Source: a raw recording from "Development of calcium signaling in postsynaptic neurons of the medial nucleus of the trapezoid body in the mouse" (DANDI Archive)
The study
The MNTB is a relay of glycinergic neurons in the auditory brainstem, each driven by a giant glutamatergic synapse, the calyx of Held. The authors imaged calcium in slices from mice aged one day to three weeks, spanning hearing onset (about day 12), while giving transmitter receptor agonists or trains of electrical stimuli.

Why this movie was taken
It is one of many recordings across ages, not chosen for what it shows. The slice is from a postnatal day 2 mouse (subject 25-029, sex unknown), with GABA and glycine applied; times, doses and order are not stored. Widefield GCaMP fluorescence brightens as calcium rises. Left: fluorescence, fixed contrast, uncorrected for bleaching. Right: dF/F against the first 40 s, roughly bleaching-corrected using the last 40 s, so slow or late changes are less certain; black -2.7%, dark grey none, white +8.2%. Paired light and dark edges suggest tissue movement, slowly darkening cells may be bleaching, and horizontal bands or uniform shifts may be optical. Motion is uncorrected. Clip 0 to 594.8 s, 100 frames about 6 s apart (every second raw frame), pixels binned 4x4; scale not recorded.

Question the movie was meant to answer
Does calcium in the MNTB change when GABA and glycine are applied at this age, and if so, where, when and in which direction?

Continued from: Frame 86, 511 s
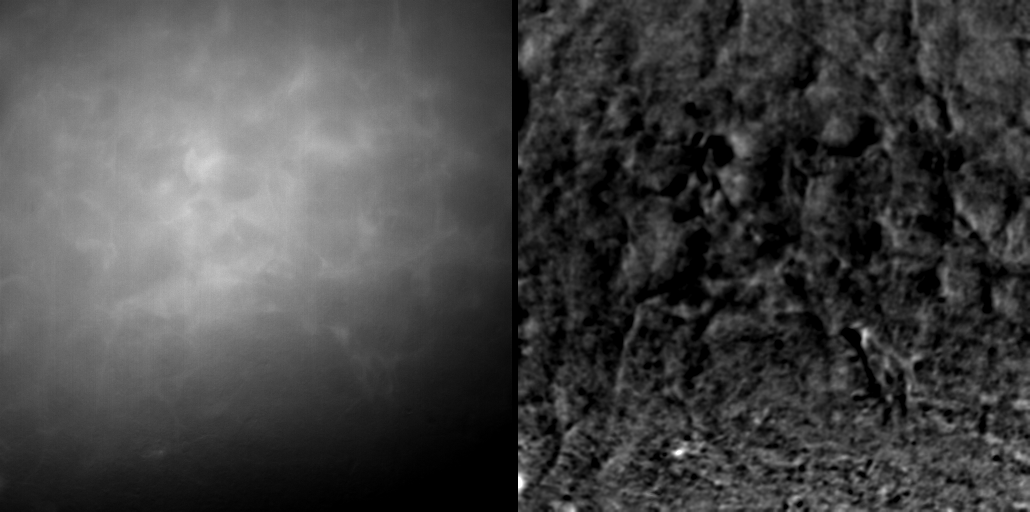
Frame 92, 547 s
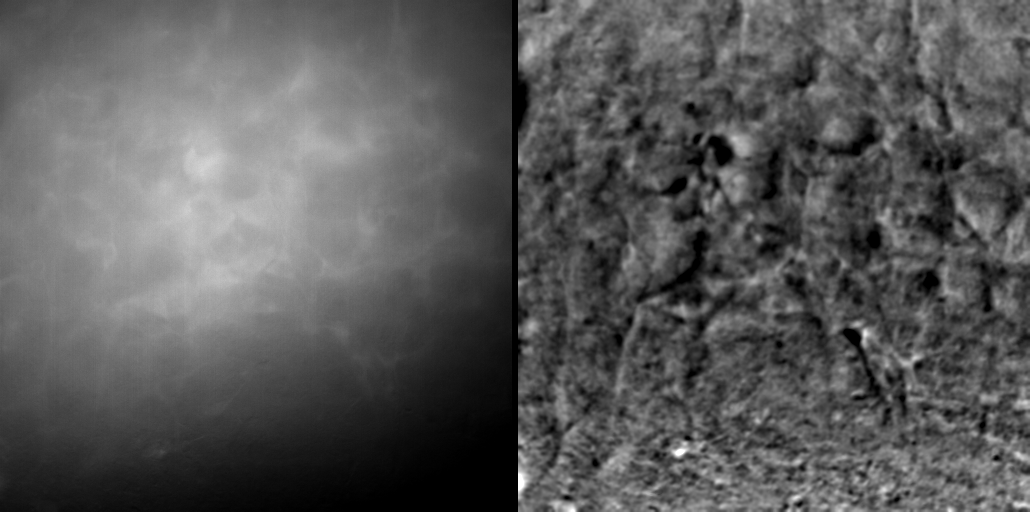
The MNTB neurons show no new calcium response, and the late lift of the dF/F map does not demonstrate recovery from inhibition. After tissue above and below the cluster darkens briefly at 523 s, somata, processes and haze lighten together through 547 s while raw fluorescence changes little. GABA or glycine washout could let calcium rise again, but changing light fits this shared lift better, and the bleaching correction pulls the map toward baseline near the end.

The small soma right of the cluster stays at its earlier level and does not brighten again, which keeps its rise looking like a single event rather than maintained depolarization. As the map leaves its floor, small dark spots near it become readable again. They were already present before 240 s and have deepened gradually, so they are not new falls in calcium; slow displacement, focus drift or bleaching explains them better, although a slow decline in resting calcium cannot be excluded.

The soft patch beside the lower cluster keeps its light body and dark lower-right border, and the lone soma keeps its paired edges, so lasting displacement still explains them best.

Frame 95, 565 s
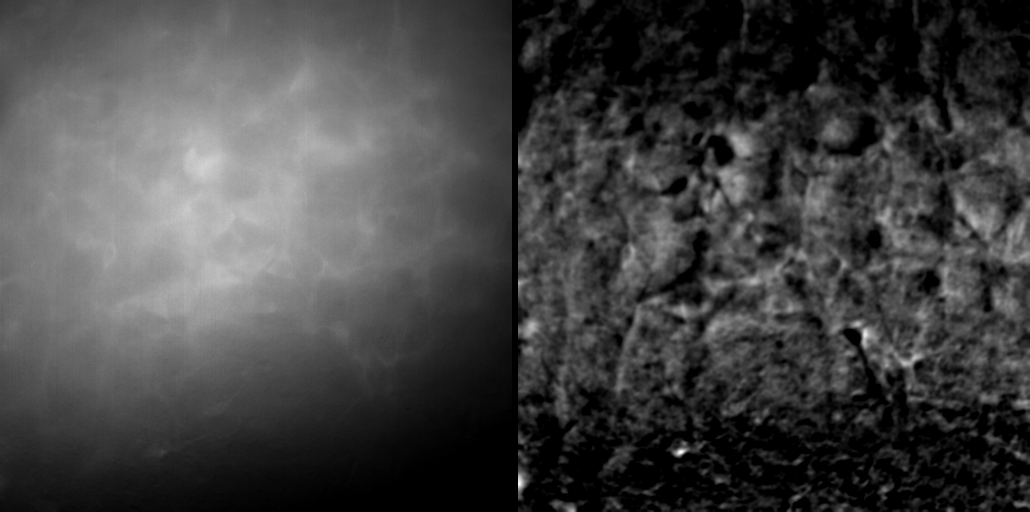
One soma with an upward process, just above the rounded area to the right of the upper cluster, may be starting to raise its calcium at 565 s. It gains slightly under 1% against tissue at the same level within 6 s, without moving. A straight dark border crosses near it in this frame, but earlier band reversals left this cell unchanged, so light alone is a poor explanation.

The other MNTB neurons remain without a calcium response, and the abrupt darkening at 565 s is very unlikely to be inhibition. Tissue above and below the cluster falls to or near the map's floor within 6 s, along straight borders that cut across cells and haze, while the labelled cluster between them hardly changes. GABA-A or glycine receptor opening should follow the neurons instead, so this is the recurring band reversal.

The small dark spots right of the cluster keep their size and depth from 547 to 565 s, so they are standing offsets rather than ongoing calcium falls. Displacement or bleaching explains them most simply; a lasting decrease is possible, but these frames enter the period used for bleaching correction, making their absolute level unreliable. The lone soma and its process also keep their paired edges, showing that the slice has not returned to its starting position.

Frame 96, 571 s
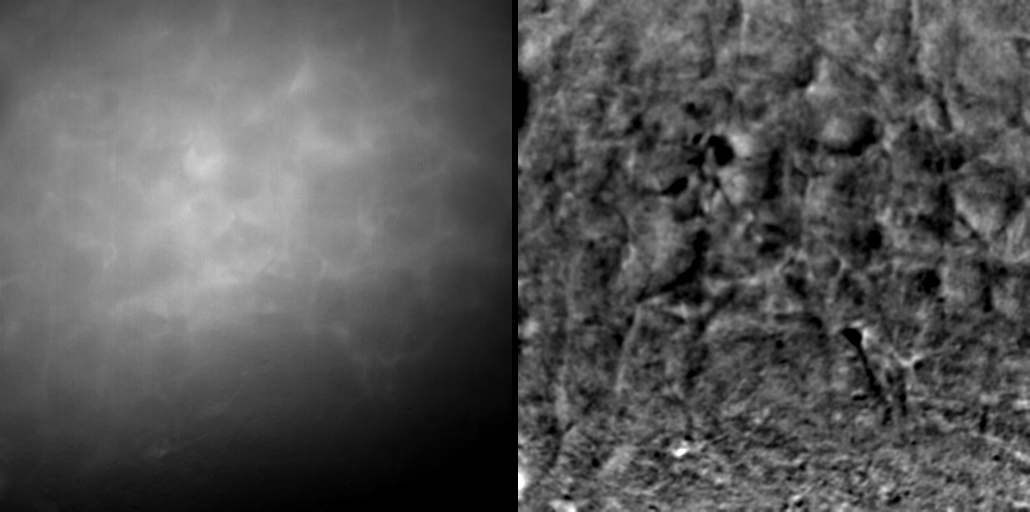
A second single cell now probably raises its calcium: the soma with an upward process, just above the rounded area to the right of the upper cluster. By 571 s it stands about 2% of the local light higher than at 559 s, brightening along its body and the base of its process in both raw fluorescence and dF/F. Neither the cell nor the structures around it move detectably, so displacement explains the step poorly, although it lies on a faint light patch with a dark edge left by earlier movement. Receptor-driven depolarization could admit this calcium, but its neighbours do not rise with it, so spontaneous neuronal activity or glial release is at least as likely.

The other MNTB neurons show no response. Tissue above and below the cluster returns to near baseline within 6 s, haze included, while the cluster between them changes little. Calcium recovering as GABA-A or glycine receptors close should instead follow individual labelled cells, so changing light remains the better explanation for the band. The lone soma's paired edges and the dark spots right of the cluster persist through the reversal, consistent with lasting displacement or bleaching; this late in the recording, bleaching correction could mask a slow, lasting calcium change.

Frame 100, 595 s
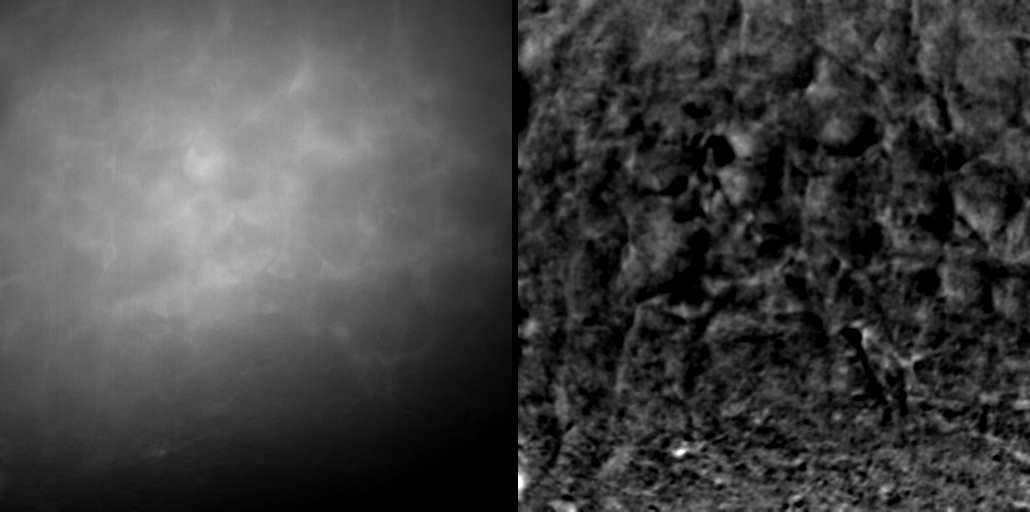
The MNTB neurons end the recording without a shared calcium response that can be attributed to GABA or glycine. The soma with an upward process above the rounded area is still brighter against its neighbours at 595 s than before 565 s, with little sign of decay, so its rise outlasts the clip. From 583 to 595 s, somata, processes and haze otherwise darken together in dF/F by a similar amount, while cells keep their raw contrast. Receptor-driven inhibition would be expected to follow labelled cells, so changing light fits better. The dark spots, the soft patch and the lone soma's paired edges persist, consistent with lasting displacement.

Across the movie, two cells gave plausible single-cell rises: the small soma right of the cluster, at 457 s and over by about 495 s, and this second soma from 565 to 571 s. They rose nearly two minutes apart and no other cell joined either of them. In the prehearing lateral superior olive these transmitters are depolarizing (PMC3777950); no large, shared rise appears here. Chloride may be low enough, or conductance shunting strong enough, to keep calcium channels closed, but that is a guess. A small or brief response could be hidden by flicker, movement or sampling, and without application times or a visible positive control, this absence does not show that the transmitters inhibit.

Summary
MNTB neurons carry GABA-A and glycine receptors, whose chloride channels can either excite or quiet a newborn neuron. If internal chloride is high, opening them depolarizes the cell and may admit calcium; if it is low, calcium should hold steady or dip.

At 0 s the GCaMP-labelled cells are at rest. Thereafter the labelled cluster shows no shared calcium response. The large changes, including the fall near 469 s and the band reversal at 565 s, involve somata, processes and haze together, or follow straight bands, so they probably reflect changing light. The slice moves in small steps, within the first minute and near 120, 324 to 336, 385 to 397 and 505 s, and slowly loses focus, leaving paired edges on the lone soma and long process through 595 s. A soft patch beside the lower cluster, seen from 96 s, changes shape with those edges and is probably displacement. Two cells rise alone without moving. A small soma right of the cluster gains a little over 2% of the local light at 457 s and is back by about 495 s. A soma with an upward process, near the upper right of the cluster, gains about 2% from 565 to 571 s and stays up to 595 s.

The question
This movie does not answer the question clearly; at most it gives a partial negative. No large, sustained calcium rise shared by the MNTB neurons appears, and the readable maps at 288 and 571 s show no group response. Two upward changes probably are calcium, each in a single cell and nearly two minutes apart, but nothing links them to GABA or glycine. For comparison, in a postnatal day 1 slice from the same dataset given the same transmitters, at least three somata brighten by about 3 to 5% against their surroundings, starting within a minute of one another after about 130 s; nothing like that grouped rise is seen here, though its application time is also unknown and this slice has heavy haze that dilutes cell signals. No fall can be assigned to the transmitters, because dimming includes the haze and the map often reaches its floor, as at 469 s. Without application times or a positive control in this slice, ineffective delivery, brief or small responses and inhibition without calcium change all remain possible.

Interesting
First, two cells rise alone with different time courses: one within about 6 s, fading over about 40 s, the other over 6 to 12 s and still raised at least 24 s later. This could be spontaneous neuronal activity, glial calcium release or a response in only a few cells; I have moderate confidence that both are calcium and low confidence in any cause. Faster imaging with a glial marker, known application times, then tetrodotoxin, store depletion or receptor blockers, would test this.

Second, the lone soma and brightest soma lose definition in raw fluorescence by 336 s, and rounded areas stand out more in dF/F by 511 to 595 s. Chloride and water entry could swell cells and distort the tissue, but the slice mainly shifts sideways and rotates by about a quarter of a degree, with no net expansion, while other structures become clearer. Drift and refocusing are therefore more likely, so confidence in swelling is low. Z-stacks with a volume marker, with and without receptor blockers, could separate these.

Third, the brightest soma keeps a dark core from 174 to 595 s. Its resting calcium may have fallen, but in raw fluorescence it gradually turns into a crescent as the focus drifts, so displacement, focus or bleaching is likelier; confidence in a calcium fall is low. Motion-corrected imaging with a calcium-insensitive red reference and a drug-free control would test this.

